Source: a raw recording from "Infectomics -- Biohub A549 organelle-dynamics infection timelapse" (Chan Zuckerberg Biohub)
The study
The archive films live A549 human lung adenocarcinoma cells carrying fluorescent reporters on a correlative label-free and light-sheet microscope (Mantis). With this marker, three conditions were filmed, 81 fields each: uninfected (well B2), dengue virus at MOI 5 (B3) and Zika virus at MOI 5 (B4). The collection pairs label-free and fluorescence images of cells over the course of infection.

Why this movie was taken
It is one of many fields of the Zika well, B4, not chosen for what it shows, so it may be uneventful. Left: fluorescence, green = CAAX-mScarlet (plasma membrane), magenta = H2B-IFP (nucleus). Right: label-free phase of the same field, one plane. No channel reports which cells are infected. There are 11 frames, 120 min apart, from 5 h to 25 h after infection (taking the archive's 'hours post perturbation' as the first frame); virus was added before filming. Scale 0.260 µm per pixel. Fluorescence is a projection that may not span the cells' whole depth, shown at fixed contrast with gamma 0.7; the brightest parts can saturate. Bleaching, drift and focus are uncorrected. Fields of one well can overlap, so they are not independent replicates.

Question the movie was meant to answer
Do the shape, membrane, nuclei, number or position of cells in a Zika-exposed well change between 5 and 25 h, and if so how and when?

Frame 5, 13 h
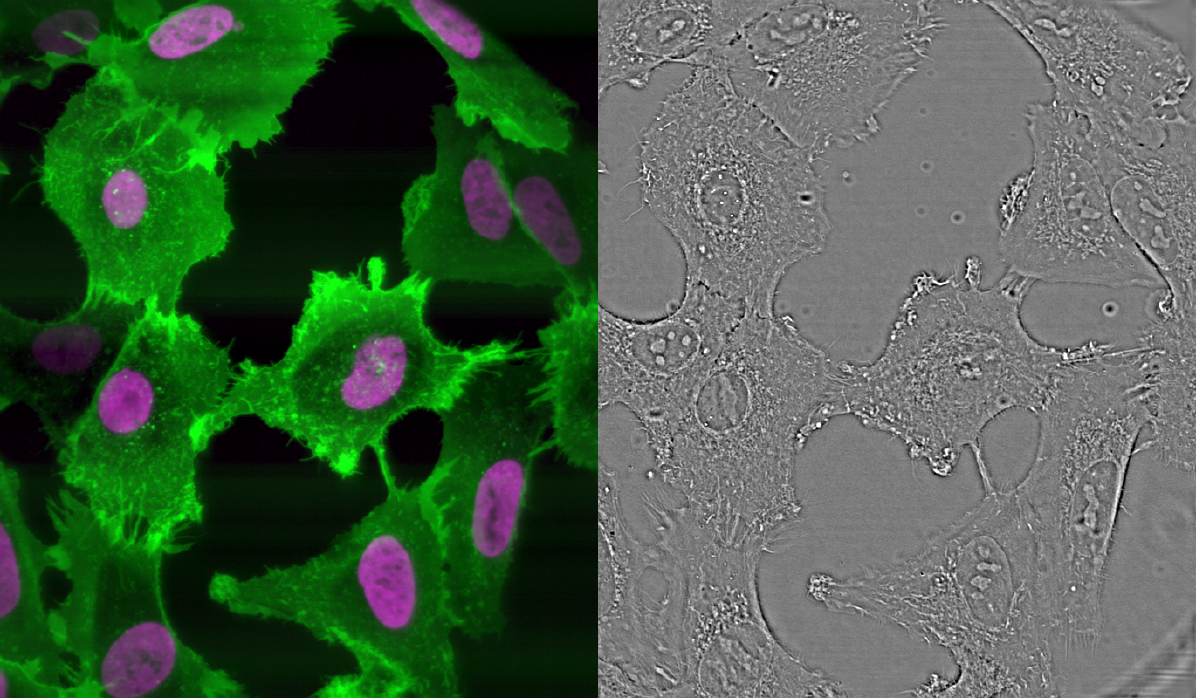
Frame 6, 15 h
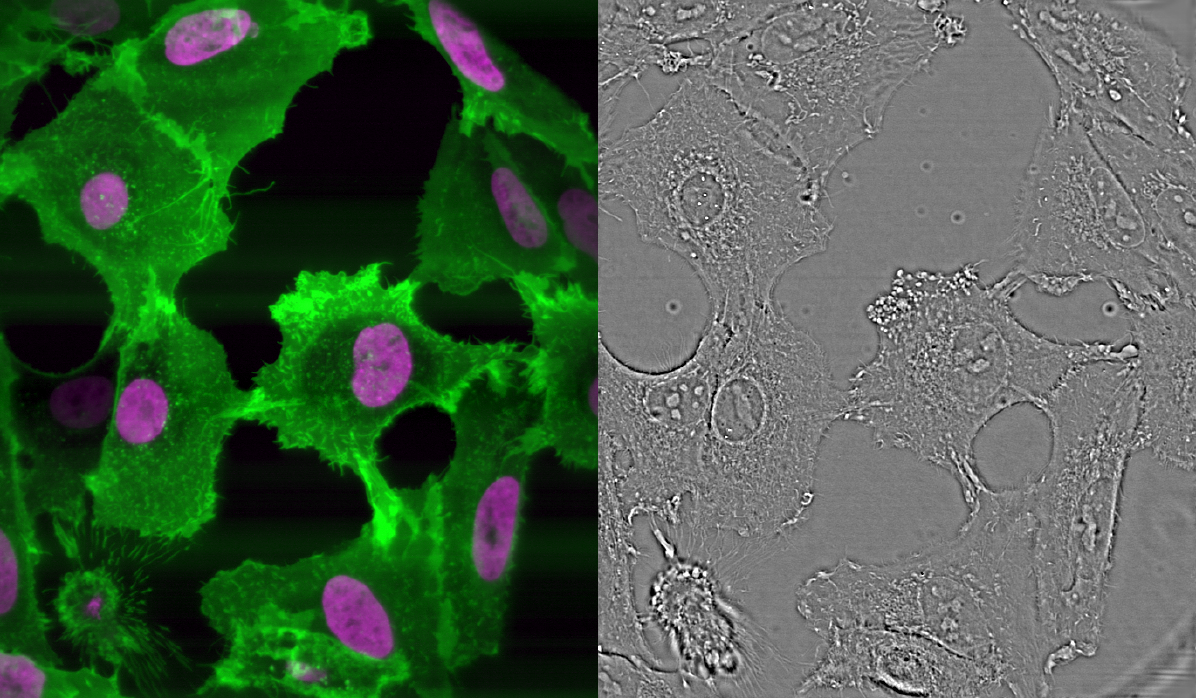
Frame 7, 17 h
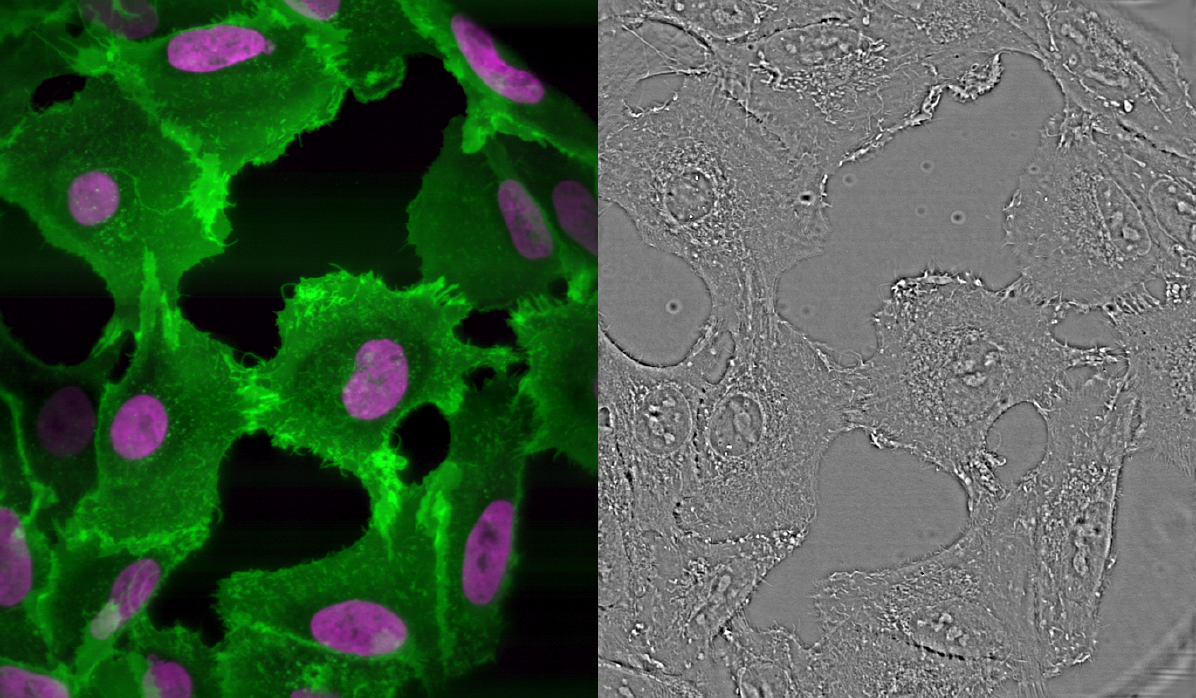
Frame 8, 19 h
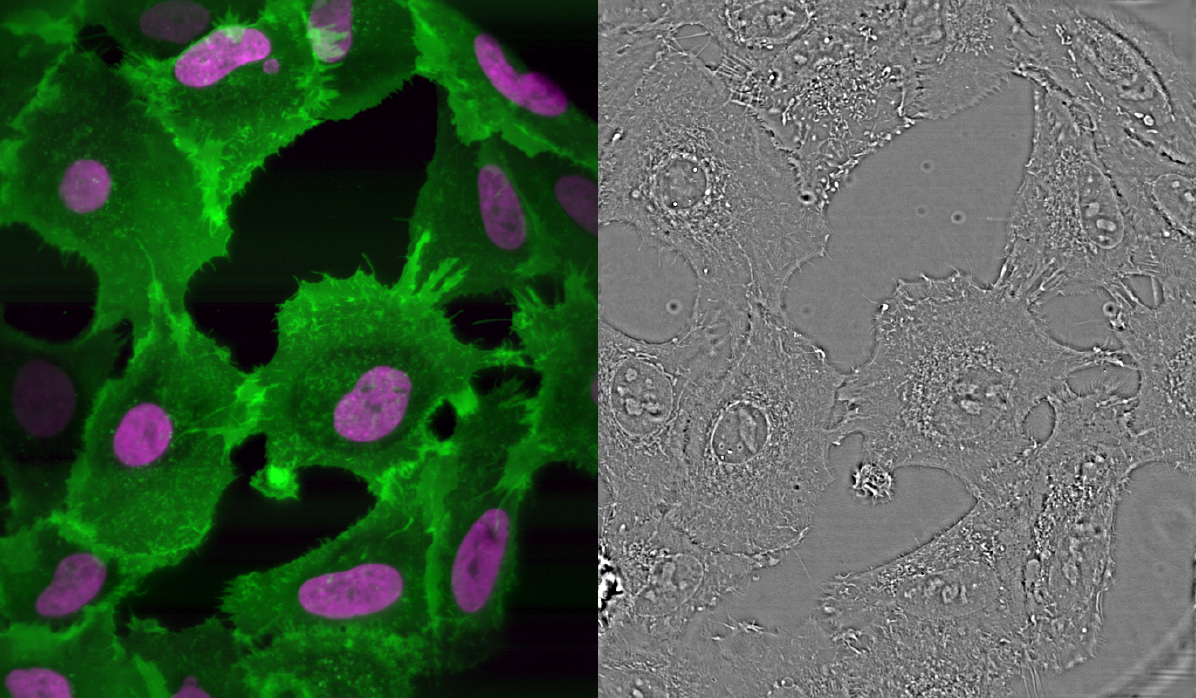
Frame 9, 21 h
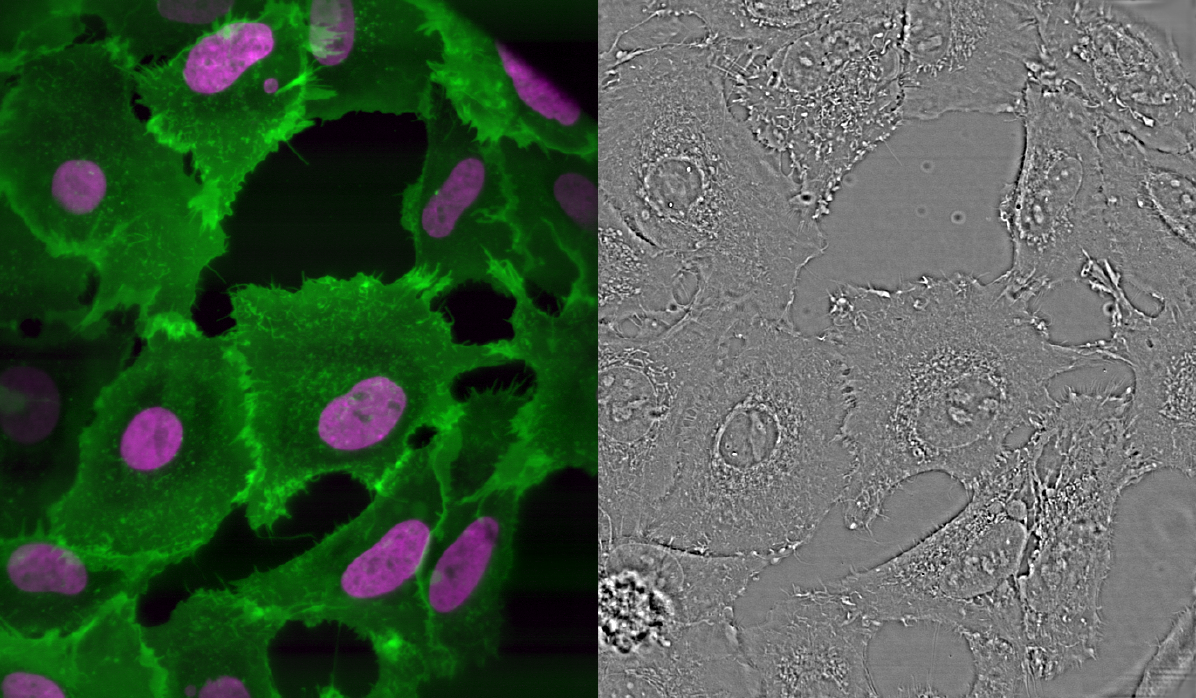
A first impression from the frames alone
A notch on one side of the nucleus lasts about ten hours and turns with it before the cell rounds. Seen: the deep cleft at 23 h is not sudden. A shallow indentation is already visible at about 13-15 h facing the left neighbour, persists at 17, 19 and 21 h, and deepens by 23 h, when it faces upward, as if the nucleus had rotated with its notch. Known: the centrosome and Golgi often sit in a nuclear concavity, and flavivirus replication membranes gather beside the nucleus. Inference: a stable juxtanuclear structure may press on the nucleus. It could be an ordinary centrosome-Golgi complex, a weak spot in the lamina or a viral replication compartment. No marker shows ER or virus. This revises the note's explanation of a new local squeeze.

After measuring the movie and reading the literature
A long-lived nuclear dent, also seen without virus
In one cell of a Zika-exposed well a shallow dent stayed at one place on the nucleus for about ten hours and turned with it, but 4 of 17 tracked nuclei in an uninfected well did the same, so the dent is not evidence of infection.

Untested first: no marker shows virus, centrosome, Golgi or lamina, so the cause of this dent cannot be tested here. What can be tested is whether it lasts, whether it turns with the nucleus, and whether uninfected cells do the same.

It lasts. From 13 to 23 h one nucleus has a concavity 0.65 to 1.78 µm deep, against 0.2-0.5 µm irregularities elsewhere. It does not simply deepen: it reaches 1.39 µm at 17 h, is barely above noise at 19-21 h, and is deepest at 23 h.

It turns with the nucleus. Nucleoli and chromatin texture give the rotation independently of the outline. The notch swings 70 degrees on screen but 34 relative to the nucleus; permuting the rotations gives p = 0.011. This is one lasting site, so a neighbour's squeeze at 23 h cannot be its whole cause.

Uninfected cells do the same. Of 17 uninfected nuclei tracked for at least six frames, 4 keep a dent at one nuclear site for 6 to 11 frames, and in all 4 it is more fixed relative to the nucleus than on screen. In the Zika well only the focal nucleus of 15 qualifies; three more automated hits are buds or touching nuclei. These are 32 tracks from six fields and one well per condition, and fields within a well may overlap, so I claim no rate and no difference. The runs were also selected for stability, which makes the p values optimistic.

Several measurements go against a tidy cause. The granular cytoplasm on the notched side was there from 5 h, which argues against a late viral mass, but it is not shown to turn with the nucleus. Uninfected dents have less granular contrast than this one, which leaves a small opening for something special here. Across all dented nuclei, dents and granular sides align poorly.

Could the imaging produce it? The projection may miss part of the nucleus, so a tilt or a fold in depth could change the apparent depth, especially the dip at 19-21 h. It is less likely to make a dent that follows the nucleoli for six frames. Gamma and saturation affect frame 1 mainly. The 2 h interval hides faster changes. The projection also hides the nucleus of the rounded cell at 25 h, so division is not shown.

The nearest paper opened, PMC13288479, shows one-sided Zika replication vesicles in about 80% of infected A549 cells by 24 h; no indentation was found in it. A viral contribution to the late deepening therefore stays possible, at about 6-7%. Verdict: a sound observation of an ordinary feature.

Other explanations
1. Viral replication mass or aggresome at the microtubule-organizing centre denting the nucleus: about 7%. For: about 80% of Zika-infected A549 cells have one-sided replication vesicles by 24 h (PMC13288479); the notch is deepest at 23 h; the focal texture contrast exceeds that of the uninfected cells measured. Against: 4 of 17 uninfected tracks have lasting dents, 1 of 15 in the Zika well; the granular side is present at 5 h; infection unknown. Not tested: no viral marker.
2. Pre-mitotic centrosome pulling or envelope folding: about 8%, for the late deepening only. For: nuclear growth and rounding by 25 h. Against: onset about 12 h before rounding, no condensation at 23 h, division not seen. Not tested in other rounding cells.
3. New squeeze by a neighbour at 23 h as sole cause: about 2%; the site predates it.
4. Separate transient dents on different sides: about 1%; nuclear-frame SD 12 degrees, p = 0.011.
5. Segmentation, focus or threshold artefact: about 2%; seen by eye and at three thresholds.

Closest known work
Nearest opened: PMC13288479. Zika and West Nile replication vesicles cluster on one side of the nucleus at the microtubule-organizing centre in A549; about 80% of Zika-infected cells by 24 h. Same: cell line, virus, one-sided perinuclear mass. Differs: fixed, stained cells; my word search found no nuclear indentation; here no viral marker, and the granular side is present at 5 h.
- PMC10754076 (opened): live imaging of Zika replication compartments converging beside the nucleus; no notch in the passages read.
- PMC10766649 (opened): SUN2 links nucleus and cytoskeleton in Zika replication, including A549; no notch in the passages read.
- PMC12174318 (opened): microtubule-linked nuclear-envelope invaginations without virus; mouse fibroblasts, DNA damage, fixed cells.
- PMC7290758 (opened): Golgi-centrosome position through the cell cycle; words for concavity gave no match.
- PMC8534263 (abstract only): lobed, indented nuclei in epithelial cells after ZO-2 loss.
- PMC2850381, PMC10791920 (abstracts only): dynein/LINC coupling of nucleus and centrosome before mitosis.
Left as new: only the time course, a dent staying at one nuclear site while the nucleus turns, in 1 Zika-well and 4 uninfected A549 nuclei. Searches cover titles and abstracts only.

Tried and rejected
- Counting dented nuclei per well by depth: merges touching nuclei and varies as much within B2 as between wells; no Zika effect claimed.
- Registering distant frames straight to frame 10: ambiguous for the early frames; frame-to-frame used instead.
- Granular mass turning with the notch: not supported over frames 1-10; p = 0.057 in frames 5-10.
- General alignment of dents with granular cytoplasm: weak or absent.
- Automated Zika-well hits other than the focal cell (3): buds or touching nuclei by eye. Of these, two show no nuclear-frame locking (p = 0.88 and 0.27); the third gave p below 0.0002 but with a nuclear-frame SD of 49 degrees and registration correlation down to 0.20, so it is unreliable.
- First tracking run failed on a numerical error and was redone.
- Not run: dengue well; whether notches precede rounding in other cells; any staining.

